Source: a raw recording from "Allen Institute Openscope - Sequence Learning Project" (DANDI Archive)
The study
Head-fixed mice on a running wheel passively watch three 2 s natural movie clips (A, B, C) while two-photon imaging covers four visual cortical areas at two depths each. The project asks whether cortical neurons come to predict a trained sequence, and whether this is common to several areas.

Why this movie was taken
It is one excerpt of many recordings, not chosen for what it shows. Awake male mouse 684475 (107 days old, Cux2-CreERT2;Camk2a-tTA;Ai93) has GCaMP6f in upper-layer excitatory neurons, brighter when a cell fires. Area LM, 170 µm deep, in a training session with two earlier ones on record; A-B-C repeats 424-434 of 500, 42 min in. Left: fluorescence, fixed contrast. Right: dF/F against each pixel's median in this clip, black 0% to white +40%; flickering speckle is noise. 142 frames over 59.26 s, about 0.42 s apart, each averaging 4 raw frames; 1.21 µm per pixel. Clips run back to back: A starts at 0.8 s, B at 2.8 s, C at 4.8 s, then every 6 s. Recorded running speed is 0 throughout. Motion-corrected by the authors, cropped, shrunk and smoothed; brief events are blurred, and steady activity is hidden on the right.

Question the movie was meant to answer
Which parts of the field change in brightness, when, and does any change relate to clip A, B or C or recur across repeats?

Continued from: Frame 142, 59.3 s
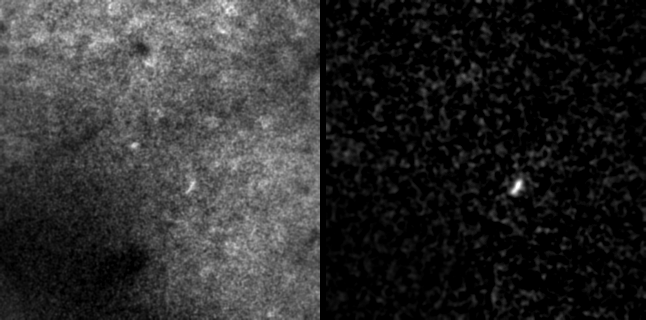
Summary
In upper-layer area LM, excitatory neurons fire sparsely. Spikes let calcium in, GCaMP6f brightens, and most signals fade within a second as calcium is cleared. While the mouse watched nearly ten A-B-C cycles, small groups of neurons fired in turn, many at the same clip phase each time.

In mid-A, a right-hand neuron, probably with its dendrite lit, responded in all ten As (weakly in the last), and an upper-left cell slightly earlier in all ten; a source beside the dark spot joined in nine. Larger groups appeared at 19.8 and 43.7 s. A lower cell fired early in about seven As. Around the A-B boundary, a shadow-side cell (five clear responses) and one right of the central spot (every B from 21.4 s) became active. Late B recruited cells around the dark spot and in the right half in most repeats, strongest from 22.3 s on. Early C was mostly quiet before a round cell fired late in nearly every C. Strength varied and responses sometimes failed. The background was on average slightly dimmest late in A and brightest in mid-B, without detectable movement or focus change.

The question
Yes, for a minority of the field. Scattered single cells and a few processes changed for about a second or less, and several were locked to clip phase beyond what shifting the cycles at random gives: the mid-A pair, the early-B cell right of the central spot, the late-B cells and the late-C round cell. Ten cycles leave finer reliability unmeasured. Some cells fired in more than one clip, notably a top-edge neuron in mid-to-late A and late C. A fixed order cannot separate visual drive from prediction, but the same field was recorded a day later with clips and grey in random order. There the mid-A pair responded to all five As, the round cell to every C at least weakly, and a right-half late-B cell to most Bs, whatever came before. That favours visual drive for these cells.

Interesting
First, a narrow, slanted process lit up 0.4-0.5 s into C at 41.2 and 59.3 s, two of ten Cs, with no lit cell body visible. It could be local dendritic calcium entry or part of a neuron outside the plane. I am fairly sure it is a calcium event, unsure which. Fast volumetric imaging of the process and its soma would tell.

Second, the shadow-side cell peaks in early B but sometimes starts in the last frame of A (20.6, 26.5, 38.7, 56.7 s) and once only in B (33.2 s). Each frame averages 0.4 s, so part of that rise may fall after B begins. In the shuffled session a source at its position fired just after some onsets of B or grey, and not at the end of As followed by A or C. That favours a response to early B or to a clip change; confidence in anticipation is low. Faster sampling with B omitted would test it.

Third, the large mid-A groups are a reliable core joined by variable cells: the upper right-hand cell fired strongly only at 19.8, 43.7 and 56.3 s. Fluctuating arousal or shared gain could recruit it on top of visual drive, though the mouse never ran; confidence is moderate to low. Pupil size and trial-to-trial correlations across all 500 repeats would test it.

